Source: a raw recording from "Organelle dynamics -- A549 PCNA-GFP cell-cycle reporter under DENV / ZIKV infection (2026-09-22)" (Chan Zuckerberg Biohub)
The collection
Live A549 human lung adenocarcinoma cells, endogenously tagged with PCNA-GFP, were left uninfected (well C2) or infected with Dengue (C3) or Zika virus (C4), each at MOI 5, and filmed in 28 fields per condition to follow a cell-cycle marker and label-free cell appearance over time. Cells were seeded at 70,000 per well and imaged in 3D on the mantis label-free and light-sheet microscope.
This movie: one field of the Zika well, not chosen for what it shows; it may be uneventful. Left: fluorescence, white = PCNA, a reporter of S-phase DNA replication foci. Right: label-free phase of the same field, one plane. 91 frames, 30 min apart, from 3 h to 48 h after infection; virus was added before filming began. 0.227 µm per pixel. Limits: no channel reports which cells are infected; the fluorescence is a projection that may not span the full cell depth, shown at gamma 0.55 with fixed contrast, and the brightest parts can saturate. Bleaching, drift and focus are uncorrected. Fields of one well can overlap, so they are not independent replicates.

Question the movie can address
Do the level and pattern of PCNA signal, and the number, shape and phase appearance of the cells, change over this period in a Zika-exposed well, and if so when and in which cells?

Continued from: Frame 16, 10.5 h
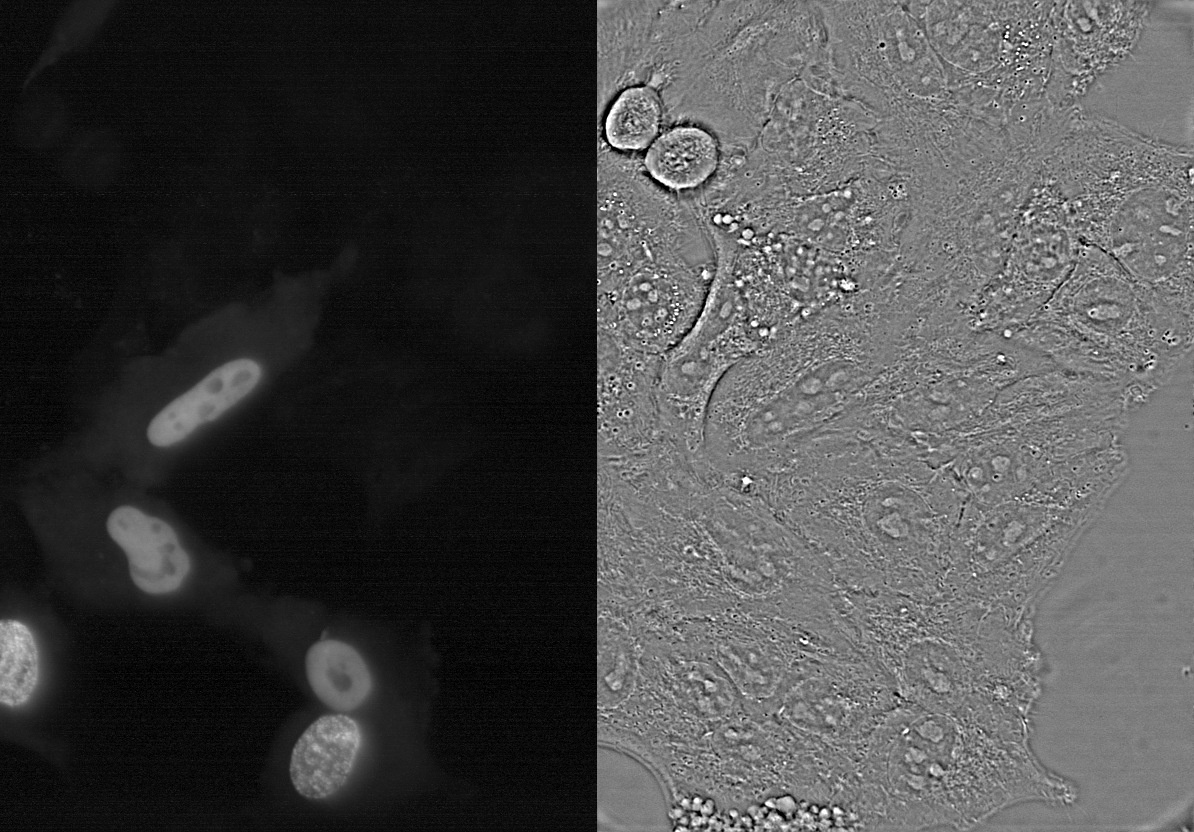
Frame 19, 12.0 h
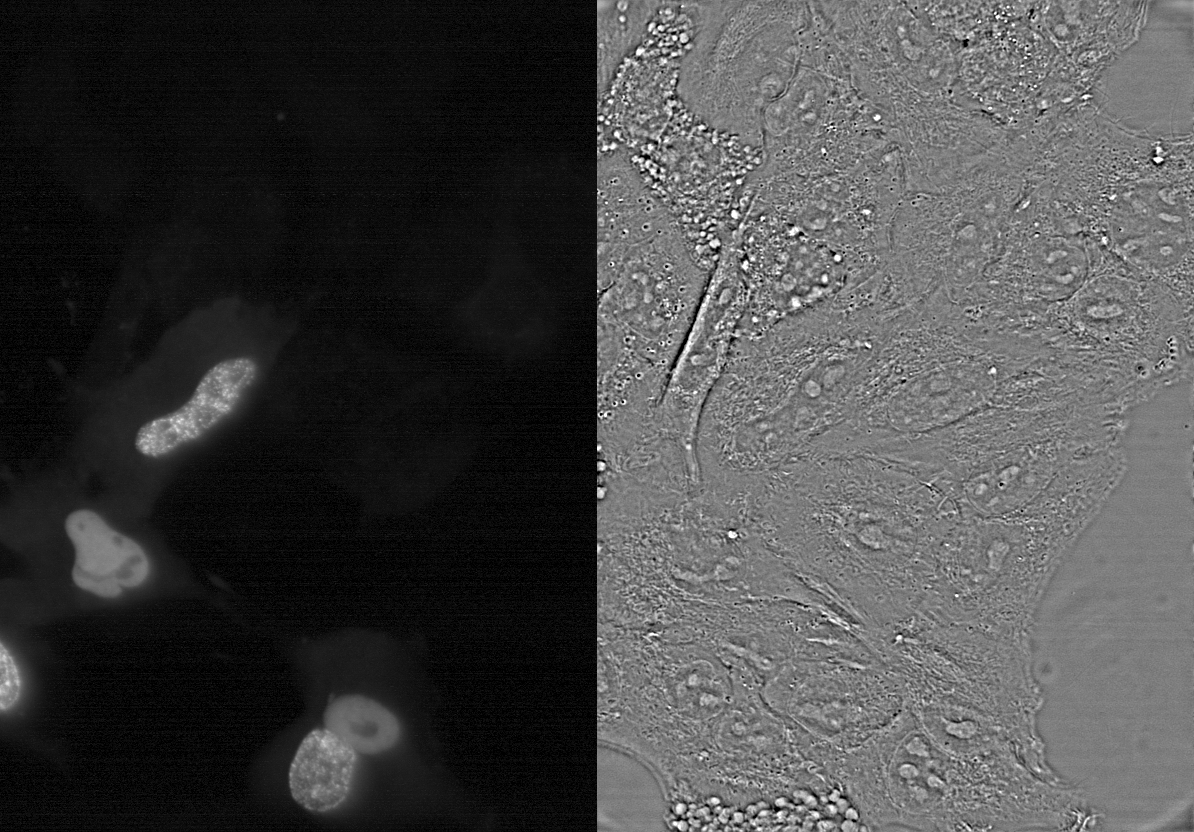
The upper daughter of the PCNA-bright division has started replicating its DNA. Its nuclear PCNA was diffuse at 11.0 h, faintly speckled at 11.5 h and gathered into many bright foci by 12.0 h while the signal between them fell, so clamps are probably being loaded from the existing pool as origins fire. Born by 8.0 h, this cell spent only about 3.5 h in G1. Its sister's nucleus remains diffuse, folded and lobed, so S entry is unsynchronised between the two; chance differences in inherited regulators such as p21 are one possible cause.

Both lower S-phase cells keep foci, the lowest now for about 7 h, while their neighbour stays diffuse.

The two round granular bodies had flattened by 11.0 h but remain packed with refractile vesicles, like the earlier vesicle-laden body. Another PCNA-faint cell rounded with retraction fibres at 11.5 h and was flat and granular by 12.0 h, probably after dividing. Cells still enter S phase and probably divide, with no clear viral block.

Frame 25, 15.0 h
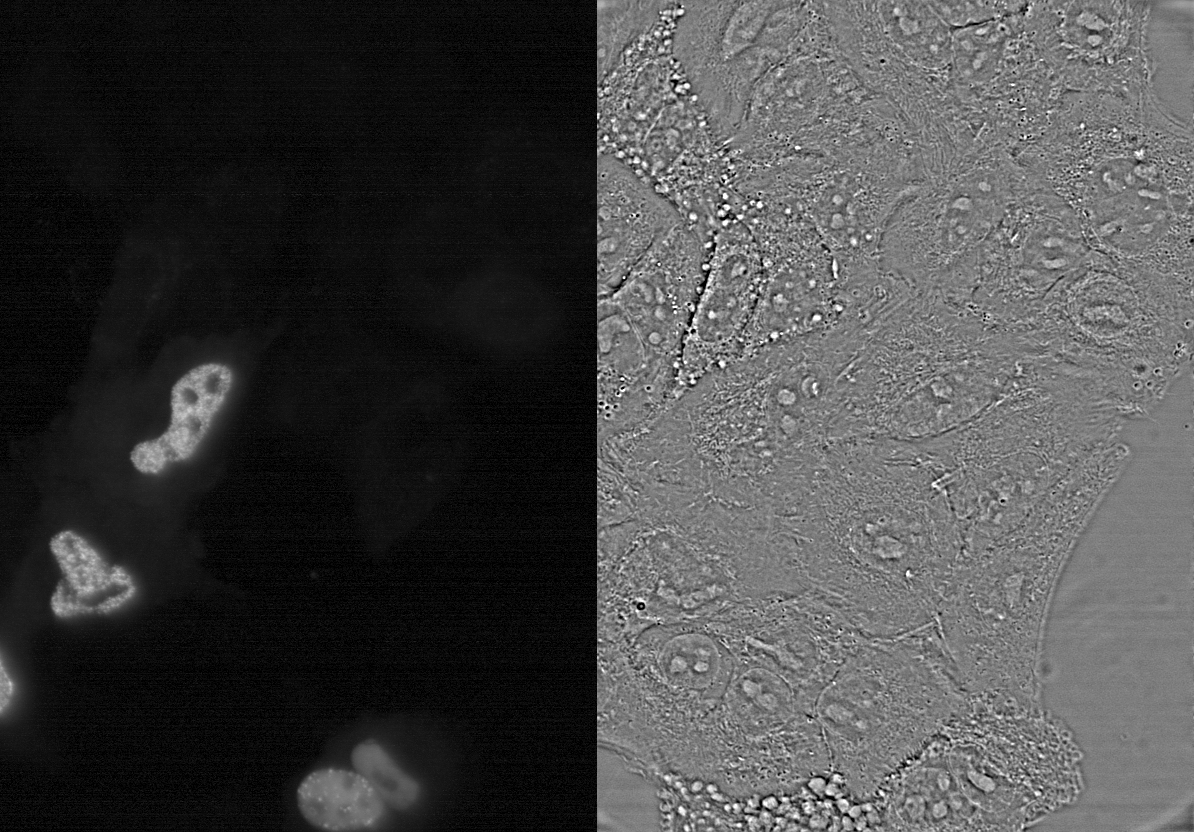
The second daughter of the PCNA-bright division has now entered S phase. Its PCNA was still smooth at 13.0 h and broke into bright foci throughout the nucleus by 13.5 h. Its G1 therefore lasted about 5.5 h, roughly 2 h longer than its sister's. Its deeply folded nucleus did not prevent replication. The sister's foci become finer and more crowded around sharply excluded nucleoli, consistent with continuing early S.

The lowest cell is finishing replication. PCNA gathered at its nuclear rim by about 14.0 h, formed coarse patches at 14.5 h, and by 15.0 h left a few spots on a rising diffuse background, as late heterochromatin is completed. Its S phase has lasted about 10 h, so the long-lived foci were probably ordinary progression. Its neighbour stays diffuse, but its nucleus becomes narrow and bent.

Around both nuclei the cytoplasm has turned granular and sharply bordered since 13.0 h. Contraction and thickening could cause this; viral ER remodelling is possible but unproven. Replication shows no evident block.

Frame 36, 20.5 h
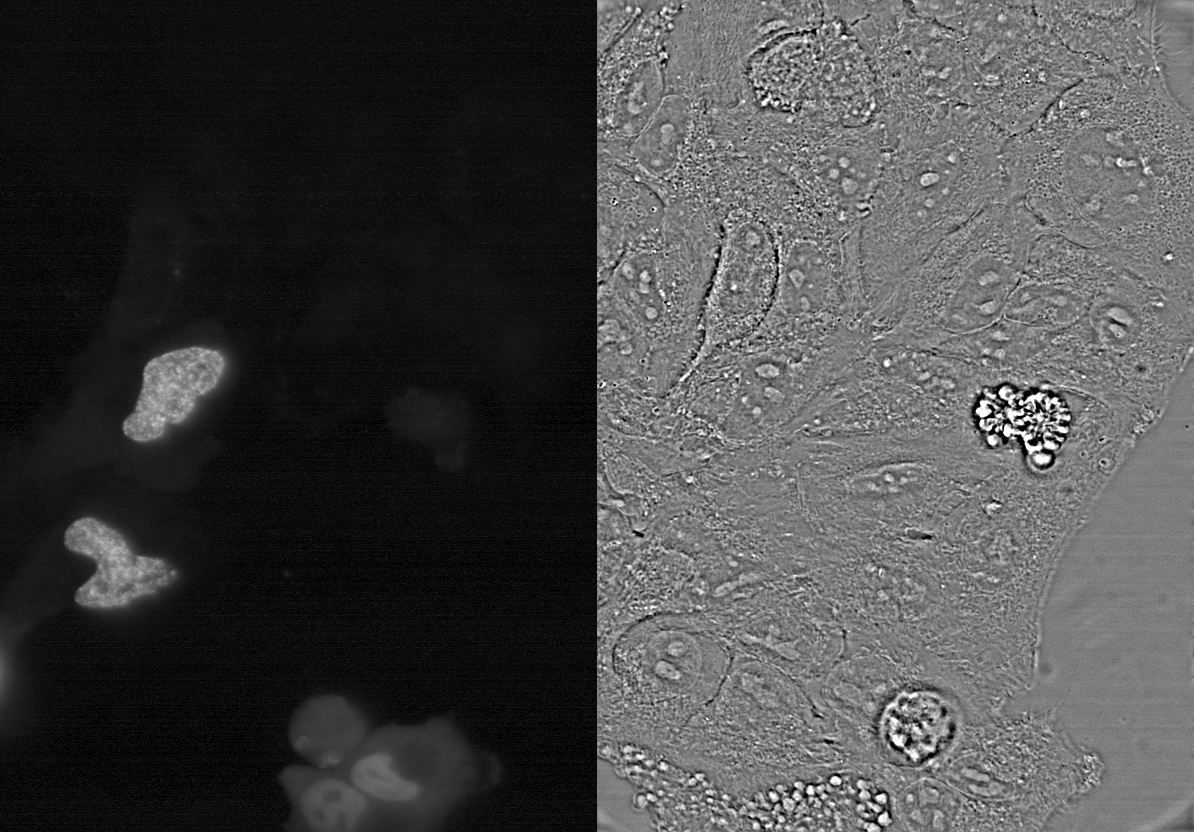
Division and the first convincing deaths now run side by side. The diffuse-PCNA cell with the bent nucleus, never seen entering S phase, had collapsed by 17.0 h. Its PCNA broke into lobes among vigorous blebs, and by 20.5 h it is a rounded ball with PCNA spread throughout, probably apoptosis followed by swelling, with nuclear containment lost.

The lowest cell beside it divides: at 17.0 h it is rounded with PCNA spread through it, by 17.5 h it is two, and by 18.0 h both re-form PCNA-filled nuclei. It entered mitosis about 1.5 to 2 h after its S phase ended. Both cells had granular cytoplasm, so that sign alone did not predict death. PCNA-faint cells divide too: one rounds at 15.5 h and is two by 16.0 h, two more round together at 17.0 h, one with a clear metaphase plate, and flatten as daughters from 17.5 h, and another pair respreads at 20.0–20.5 h.

A spread, PCNA-faint neighbour of these divisions collapses abruptly between 18.5 and 19.0 h and still blebs heavily at 20.5 h, probably also dying. Zika could contribute, but infection in these cells is unknown.

The two sister nuclei keep replicating; their PCNA forms a slightly coarser network and the upper nucleus enlarges, consistent with progression toward mid S.

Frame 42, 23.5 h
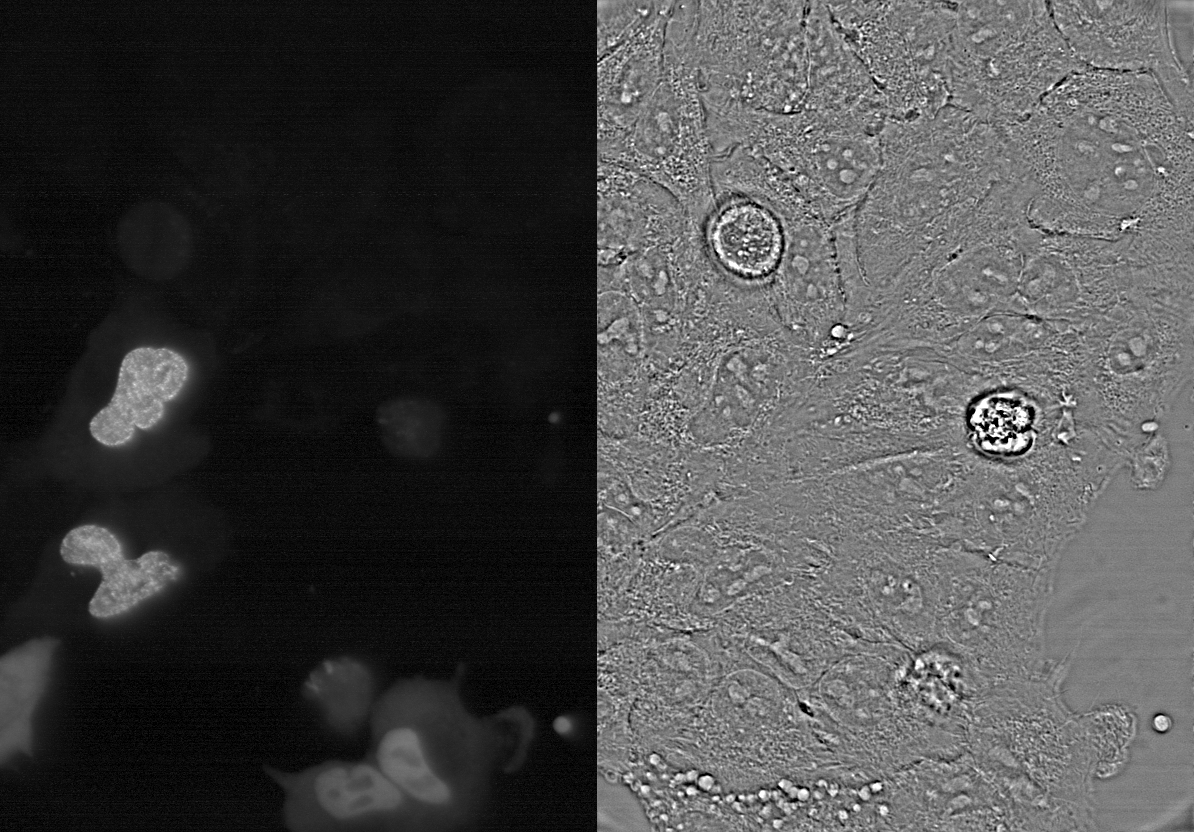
The two sister cells are still copying their DNA and are moving into a mid-S pattern. From about 22.5 h, PCNA lines the nuclear rim and gathers around the nucleoli, most clearly in the upper nucleus, as expected when clamps load on peripheral and perinucleolar heterochromatin. The upper sister is now about 11.5 h into S phase. That exceeds the roughly 10 h of the lowest cell but is not slow here: uninfected cells in this experiment held foci for 13 to 19 h.

Below them, the lowest cell's two daughters carry diffuse PCNA and clear nucleoli, as in G1. In one, the nucleus curves around a rounded, PCNA-poor zone of cytoplasm, probably packed with organelles.

The two dying cells diverge. The swollen ball crumples between 22.0 and 23.0 h into a granular remnant but keeps much of its diffuse PCNA, so any membrane leak is incomplete. The blebbing cell instead condenses into a compact body by 23.5 h, supporting apoptosis.

A PCNA-faint cell at the free edge contracts at 21.0–21.5 h and is flat by 22.0 h, with two nuclei there by 22.5 h, so it probably divided. A granular one inside the patch withdraws its tail by 23.0 h and is a smooth sphere at 23.5 h, probably rounding for mitosis, although death remains possible.

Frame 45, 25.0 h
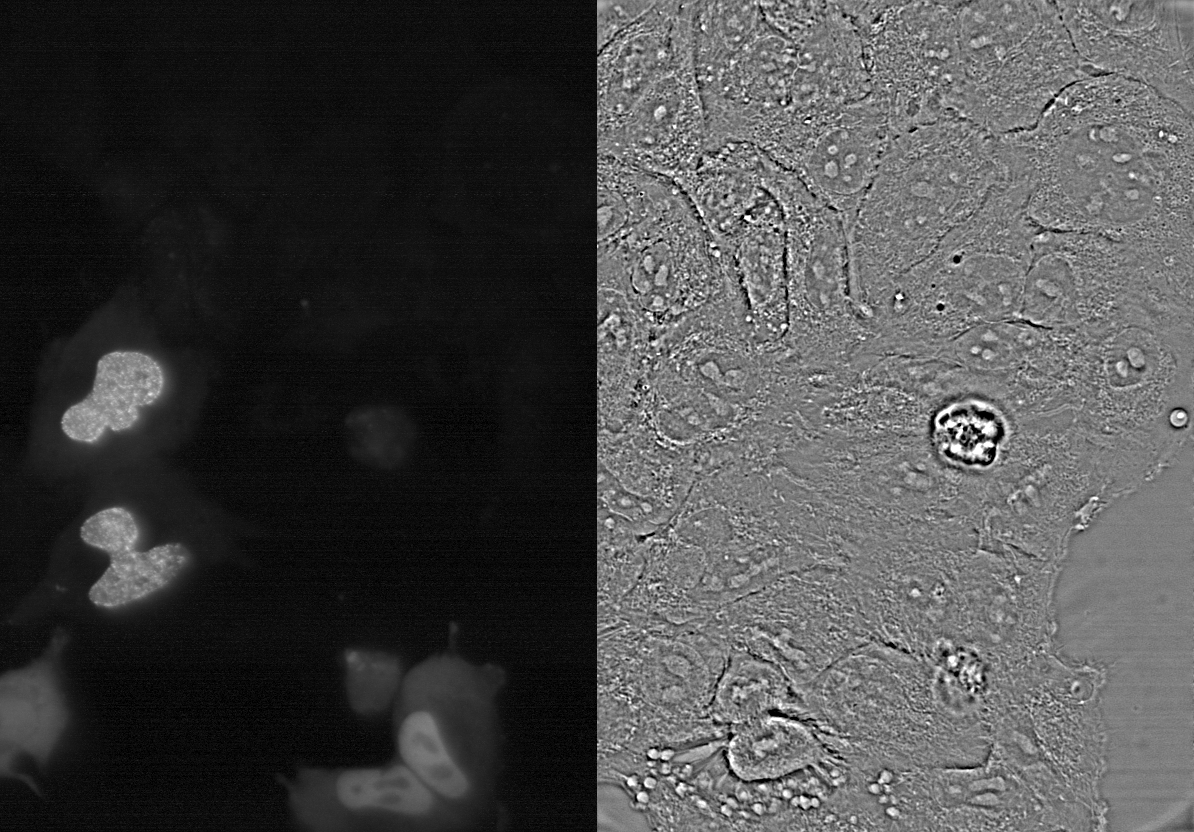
The PCNA-faint sphere was in mitosis: by 24.0 h it had become two unequal, blebbing bodies, each with a faint PCNA haze, and by 24.5 h they had flattened into thin cells among their neighbours. This division settles the doubt about death and shows that cells can still divide about 24 h after virus was added, although this cell's infection status is unknown.

The two sister nuclei keep replicating but now differ. The lower one's foci become more distinct, while the upper one's foci lose contrast although its rim stays lined. They are about 13 h (upper) and 11.5 h (lower) into S phase, still within the 13 to 19 h that uninfected cells of this experiment took, so replication is not measurably slow. The lowest cell's daughters remain diffuse.

Near the lower edge, a PCNA-faint cell develops steep borders and loses visible nucleoli at 24.5 h, and by 25.0 h it is a furrowed pair with separate chromosome masses, drawn in on retraction fibres, so it has passed through mitosis to telophase within about an hour. The apoptotic body stays compact, and the granular remnant shrinks.

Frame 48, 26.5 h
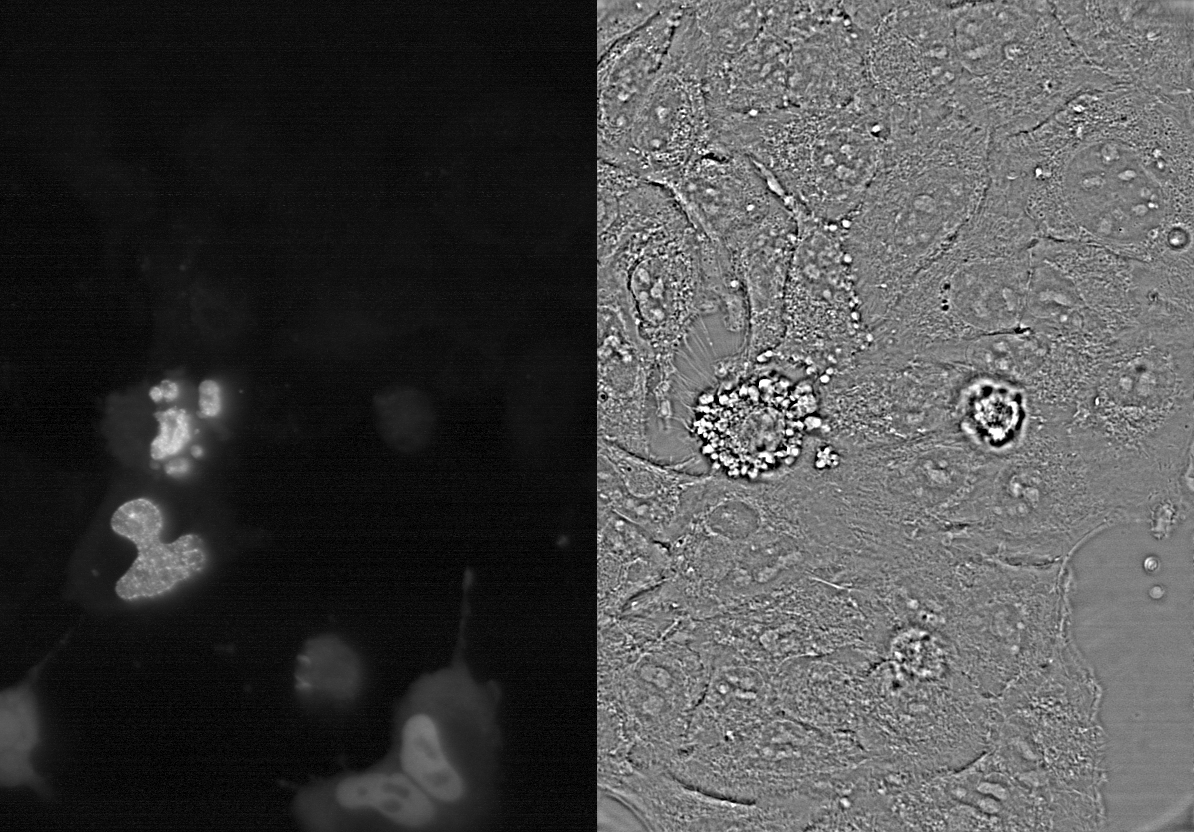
The upper sister cell has died abruptly while still in S phase. At 26.0 h its nucleus was intact and finely patterned with PCNA foci; by 26.5 h it had broken into several compact, PCNA-bright bodies. The cell body has contracted into a mass of refractile blebs or vesicles, leaving retraction fibres across its old footprint. This fits apoptosis, with caspase-driven chromatin condensation, nuclear fragmentation and cortical contraction. Mitosis is unlikely, because envelope breakdown would have spread PCNA through the cell, as it did in the mother. Death came about 14.5 h after S entry, and its foci faded rather than coarsening into late-S clumps beforehand. Replication stress or Zika could have contributed, but neither is measured here.

The lower sister still carries discrete foci, about 13 h into S phase, so shared ancestry has not produced simultaneous death. The G1 daughters stay diffuse; one extends a long, thin process.

The telophase pair near the lower edge had flattened by 25.5 h, completing division. A neighbour tightens its border at 25.5 h and relaxes by 26.0 h without a resolved division.

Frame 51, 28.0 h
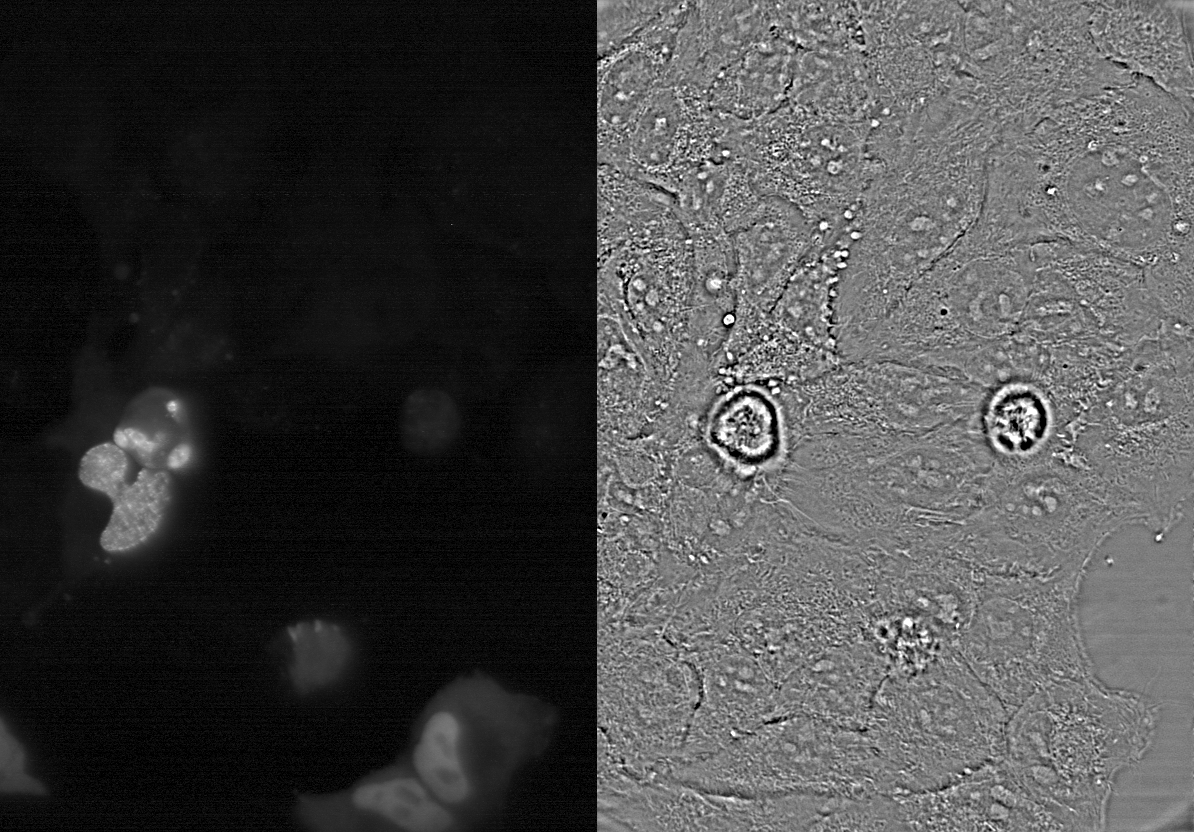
The dead upper sister has moved from apoptotic blebbing to a smooth, swollen stage. Its nucleus had split into rounder PCNA-bright bodies by 27.0 h; by 27.5 h the blebs had largely gone, and by 28.0 h it is a rounded ball with a few PCNA-rich fragments pushed to one side. Vigorous actomyosin contraction has probably ended as energy fails and water enters. The fragments still hold most of the PCNA, so condensed chromatin or residual envelope probably retains it. Neighbours have closed over the footprint it left. The inner apoptotic body is also becoming rounder and smoother.

The lower sister moves up against this corpse, trailing a thin tail. Its PCNA is still in fine foci with a rim at about 14.5 h of S phase, the age at which its sister died and an ordinary S-phase length for uninfected cells of this experiment, so time spent replicating does not by itself set the time of death.

One G1 daughter withdraws its long process and sends a ruffling lamella toward the free edge at 27.5 h, so it has repolarised. Both daughters' PCNA remains diffuse.

